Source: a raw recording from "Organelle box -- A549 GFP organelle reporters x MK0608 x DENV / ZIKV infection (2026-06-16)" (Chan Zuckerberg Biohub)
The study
Live human A549 lung adenocarcinoma cells carrying one GFP organelle marker and one mCherry virus reporter are filmed with or without dengue or Zika virus, in MK-0608 (an inhibitor of viral genome replication) or DMSO vehicle.

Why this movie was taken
It is one of 9 fields of the uninfected, 30 µM MK-0608 condition, a drug-only control for the Zika wells; nobody chose it for what it shows. Top left: GFP-G3BP1 (stress granule marker), maximum projection that may not span the whole cell depth. Top right: label-free phase, one plane. Bottom left: mCherry pAL17, the ZIKV translocation sensor; from general knowledge, such sensors are anchored in the endoplasmic reticulum and enter the nucleus when cut by viral protease. Bottom right: merge, GFP green, mCherry magenta. Spinning-disk confocal, 0.353 µm per pixel; 4 frames at 0, 6, 12 and 18 h after the first frame. The time of drug addition is not given. Cells can move, divide or detach unseen between frames. Contrast is fixed, gamma 0.7, and the brightest parts can saturate; bleaching, drift and focus are uncorrected.

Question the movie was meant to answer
In uninfected cells given MK-0608, how do G3BP1 distribution, the sensor's location and brightness, and cell number and shape compare across the four time points?

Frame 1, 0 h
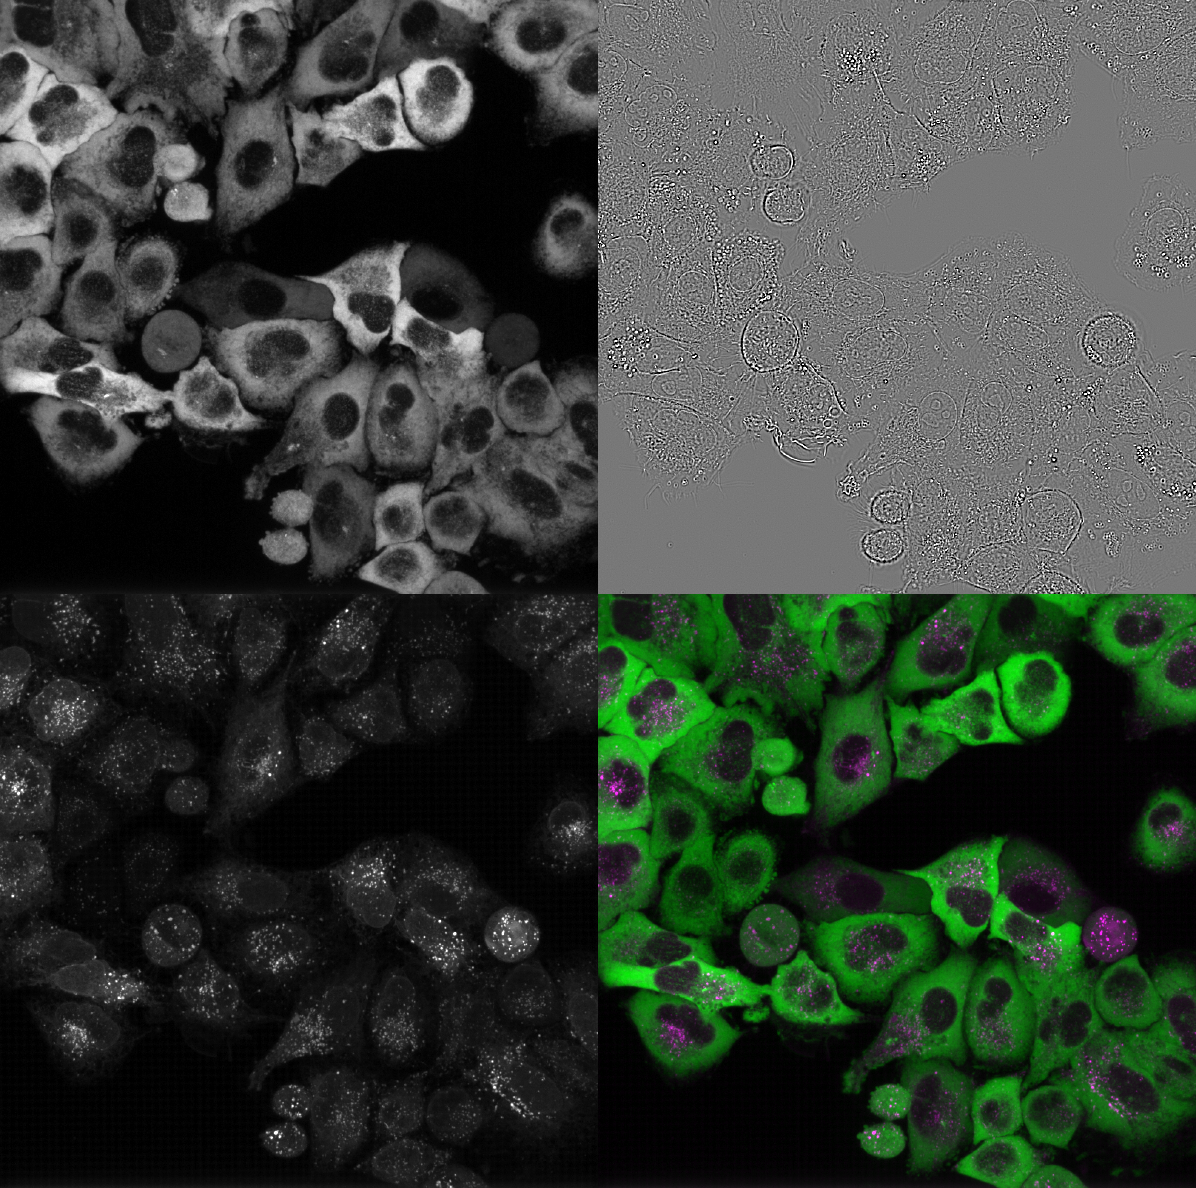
These A549 lung adenocarcinoma cells carry two readouts of viral infection, and here there is no virus to trigger them. G3BP1 is an RNA-binding protein that normally stays dispersed in the cytosol. When translation stalls and untranslated mRNA accumulates, it condenses with that RNA into stress granules. The pAL17 sensor should stay tethered to the ER until the Zika protease cuts it and frees mCherry to enter the nucleus. MK-0608, a nucleoside analogue, targets the viral polymerase, so this condition asks whether the drug alone stresses cells, shifts the sensor or slows growth.

At this point the cells look largely unstressed. G3BP1 fills the cytoplasm smoothly and is largely excluded from nuclei, with only occasional small bright specks and no field of granules; its level varies greatly between neighbours, probably from unequal expression. The sensor shows faint cytoplasmic signal plus many puncta, often clustered beside the nucleus. Many nuclei carry a faint rim and a haze typically no brighter than the cytoplasm beside them, which is a baseline and not translocation. The puncta may be mCherry, which resists acid and proteolysis, accumulating in lysosomes, or sensor aggregates.

Most cells are spread in patches with open substrate between them. Three smooth, round cells, one of them cut by the lower edge, lack a G3BP1-excluding nucleus, suggesting mitosis. In one, about 22 µm across, a sensor-free zone crosses the middle, as expected where a spindle and its chromosomes keep membranes out. Smaller round pairs, about 15 µm across, could be new daughters or detaching cells.

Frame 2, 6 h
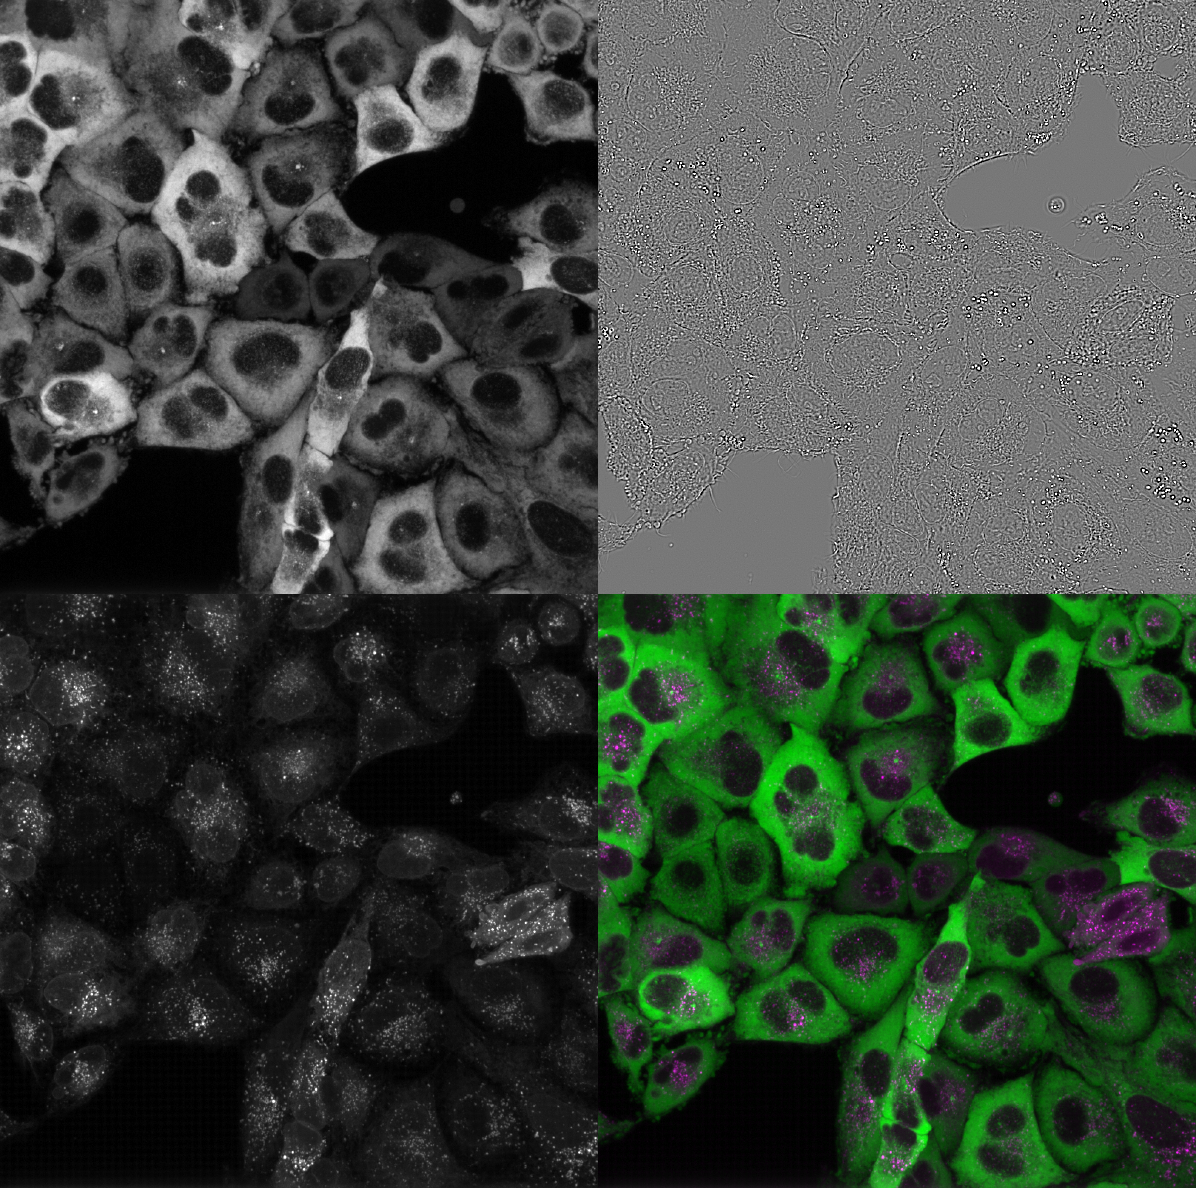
The uninfected cells are still growing in the presence of MK-0608: they have spread and multiplied into a more continuous sheet, and the open substrate has shrunk from roughly 28% to 14% of the field. The rounded cell with dim G3BP1 and strong sensor signal is gone, and two flat, adjoining cells with matching expression sit in its place. They are very probably its daughters, which supports the mitosis reading. A second dim-G3BP1 pair mid-field and a rounded pair near the upper edge, each cell with its own nucleus, also suggest recent divisions.

The earlier small round pairs have gone too; respreading fits the crowded sheet, but detachment or movement cannot be excluded, and a fragment about 5 µm across carrying both markers lies in the upper gap. Where one pair sat there is now a large, G3BP1-rich cell with several nuclear profiles. It may have migrated in; re-fusion of that pair after a failed division is possible but was not seen.

G3BP1 remains diffuse in the cytosol. Several cells carry one or a few small specks beside the nucleus, probably local aggregates rather than the many scattered granules of a translation arrest. The sensor stays in perinuclear puncta without clear nuclear filling, even in the bright pair, as expected without viral protease.

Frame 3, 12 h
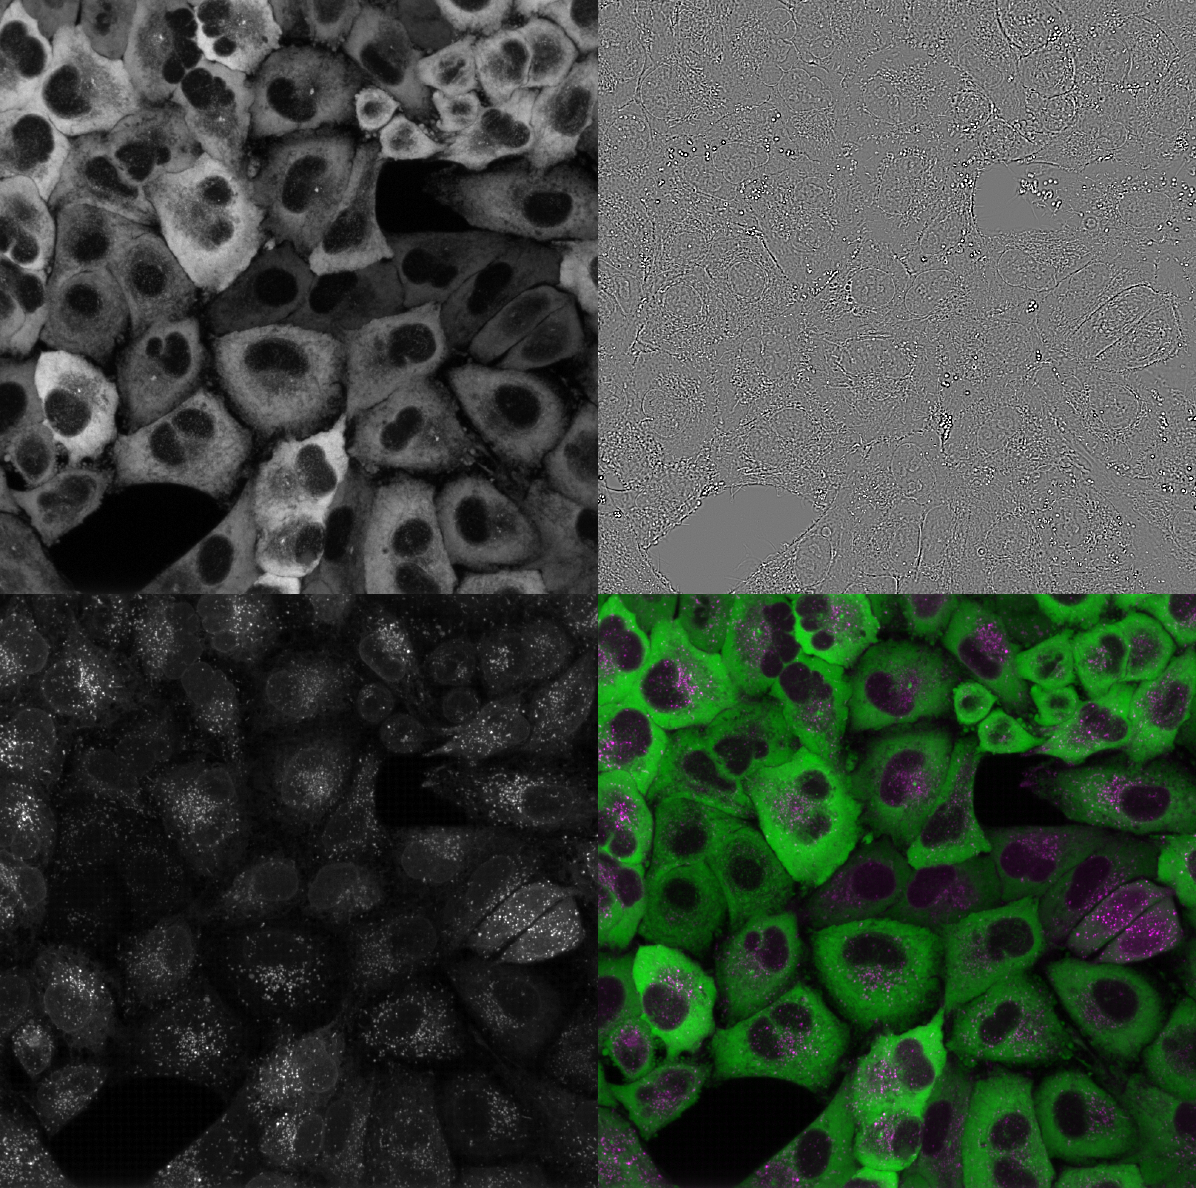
The uninfected sheet keeps closing under MK-0608: cells spread and migrate into the remaining free substrate, leaving two small gaps. The dim-G3BP1 pair at mid-field has flattened and enlarged, as daughters do when they re-enter interphase, and the rounded pair near the upper edge seems to have respread too. Nearby, two bright-G3BP1 cells that bordered the gap are replaced by about four compact cells with small nuclei, probably their progeny, though migration or early detachment could also explain this. The stretched bright cell in the lower part of the field has contracted into a compact pair with its neighbour. Many other cells have not divided, and several keep their lobed nuclei.

G3BP1 stays diffuse. At least two cells retain a single speck in the nuclear indentation, a persistence that favours a stable aggregate over a new stress response. The sensor remains punctate and perinuclear; faint rims around some nuclei fit anchoring in the nuclear envelope, which is continuous with the ER. Weak haze over nuclei falls short of clear translocation.

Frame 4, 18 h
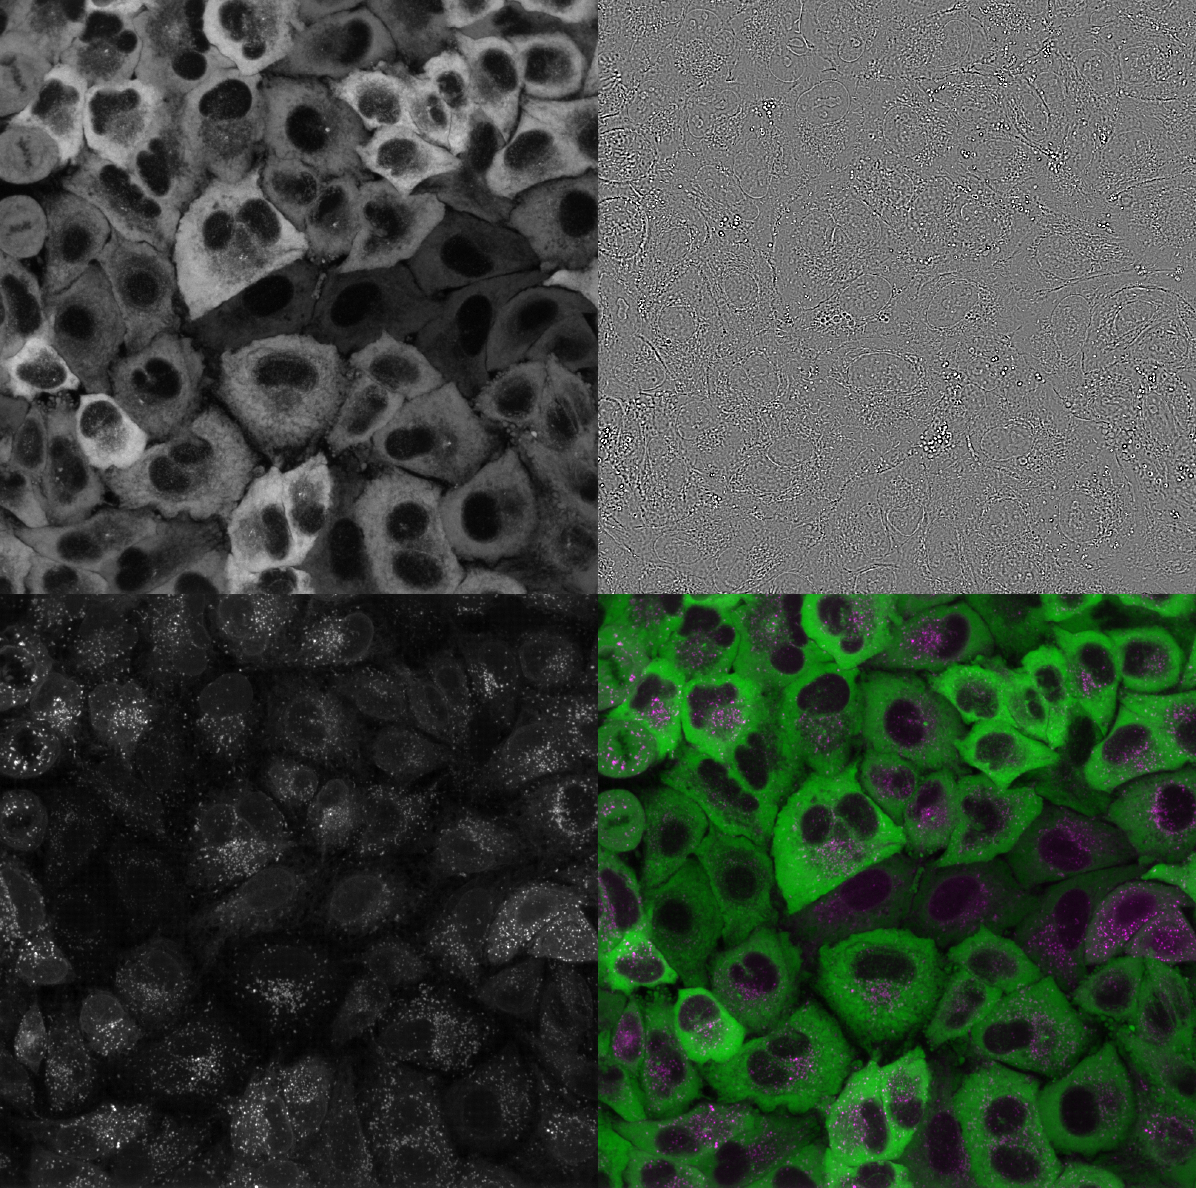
The uninfected cells have closed both remaining gaps and are still cycling at near-confluence under MK-0608. Three rounded cells at the left edge are in metaphase: G3BP1 fills each cell now that the nuclear envelope has broken down, and its exclusion from the condensed chromosomes outlines a plate seen edge-on. Their sensor puncta ring that central region, probably because the spindle excludes organelles; in other human cells the spindle sits in a membrane-free zone with endomembranes packed outside it (PMC9066052).

Several large cells have given way to smaller, similarly bright pairs, very probably daughters. The cell with one G3BP1 speck beside its nucleus now appears as two, only one with an obvious speck, which fits a stable aggregate inherited by one daughter. Other cells keep two nuclei or a lobed nucleus without dividing.

G3BP1 shows no widespread granules, and the sensor remains punctate, with faint rims and haze but no convincing nuclear filling. Over these 18 h the drug neither visibly triggered stress granules nor prevented division; judging subtler slowing needs more closely spaced frames and matched vehicle wells.

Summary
These uninfected A549 cells carry two infection readouts: G3BP1, which condenses into stress granules when translation stalls, and a sensor that viral protease would release from the ER into the nucleus. MK-0608 targets the viral polymerase, so the film shows how cells behave under the drug alone. At 0 h the cells lie in patches with diffuse cytosolic G3BP1, a punctate sensor and three probable mitotic cells, one cut by the edge. By 6 h they have spread into a more continuous sheet, and a flat pair with matching expression has replaced the rounded, sensor-bright cell, very probably its daughters. By 12 h only two small gaps remain, and one dim-G3BP1 pair has flattened and enlarged, as daughters do in interphase. By 18 h the sheet has closed, and three cells at its edge are in metaphase, with G3BP1 filling the cell around the chromosome plate. Neither readout visibly switched on, so growth and division continued without obvious stress.

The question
The movie answers most of this. G3BP1 stays diffuse and cytosolic in all four frames, with occasional specks that do not increase and no widespread granules; its entry into the chromosome region at 0 and 18 h reflects mitosis. The sensor stays punctate and often perinuclear; typical nuclear haze equals that of nearby cytoplasm throughout. Its typical brightness within cells hardly changes, and it varies far more between cells, although the film was not corrected for bleaching. Cell number rises from about 50 to nearly 70 by a rough hand count, with migration into the field contributing, and open substrate falls from about 28% to 2%. Cells go from patchy to crowded and more polygonal. Two uninfected vehicle fields also keep diffuse G3BP1 and an unfilled nucleus and close their gaps, whereas a Zika-infected vehicle field shows many scattered G3BP1 granules by 12 h and filled nuclei in most cells by 18 h. Both readouts can therefore respond, and no gross drug effect is apparent. Brief granules between frames, modest slowing of division and dose timing remain unresolved, since fields of one well are not independent replicates.

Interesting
First, several large cells keep two or more nuclear profiles or a deeply lobed nucleus without visibly dividing, for example the G3BP1-rich cell left of centre from 6 to 18 h, whose origin was not seen. This could mean polyploidy after failed cytokinesis. I am confident of the shapes but not the cause. Other such nuclei were already present at 0 h and occur in uninfected vehicle cells too, so the drug need not explain them. A DNA stain, ploidy measurement and frequent imaging would test it.

Second, sensor puncta often gather in the nuclear indentation, where the centrosome and lysosomes commonly sit. Lysosomal turnover of the sensor is plausible, with moderate confidence, because mCherry keeps fluorescing in lysosomes (PMC3931630). LAMP1 co-staining, mCherry immunoblots and lysosome inhibition would separate this from ER aggregates.

Third, a few cells hold one juxtanuclear G3BP1 speck across frames, and after a probable division only one daughter shows an obvious speck. Similar specks occur in uninfected vehicle cells, so they are not a specific drug response. Each may be a stable aggregate near the centrosome; confidence is low at 6 h intervals. Frequent imaging, pericentrin, TIA1 and poly(A) RNA staining, and cycloheximide (which dissolves stress granules) would distinguish it.

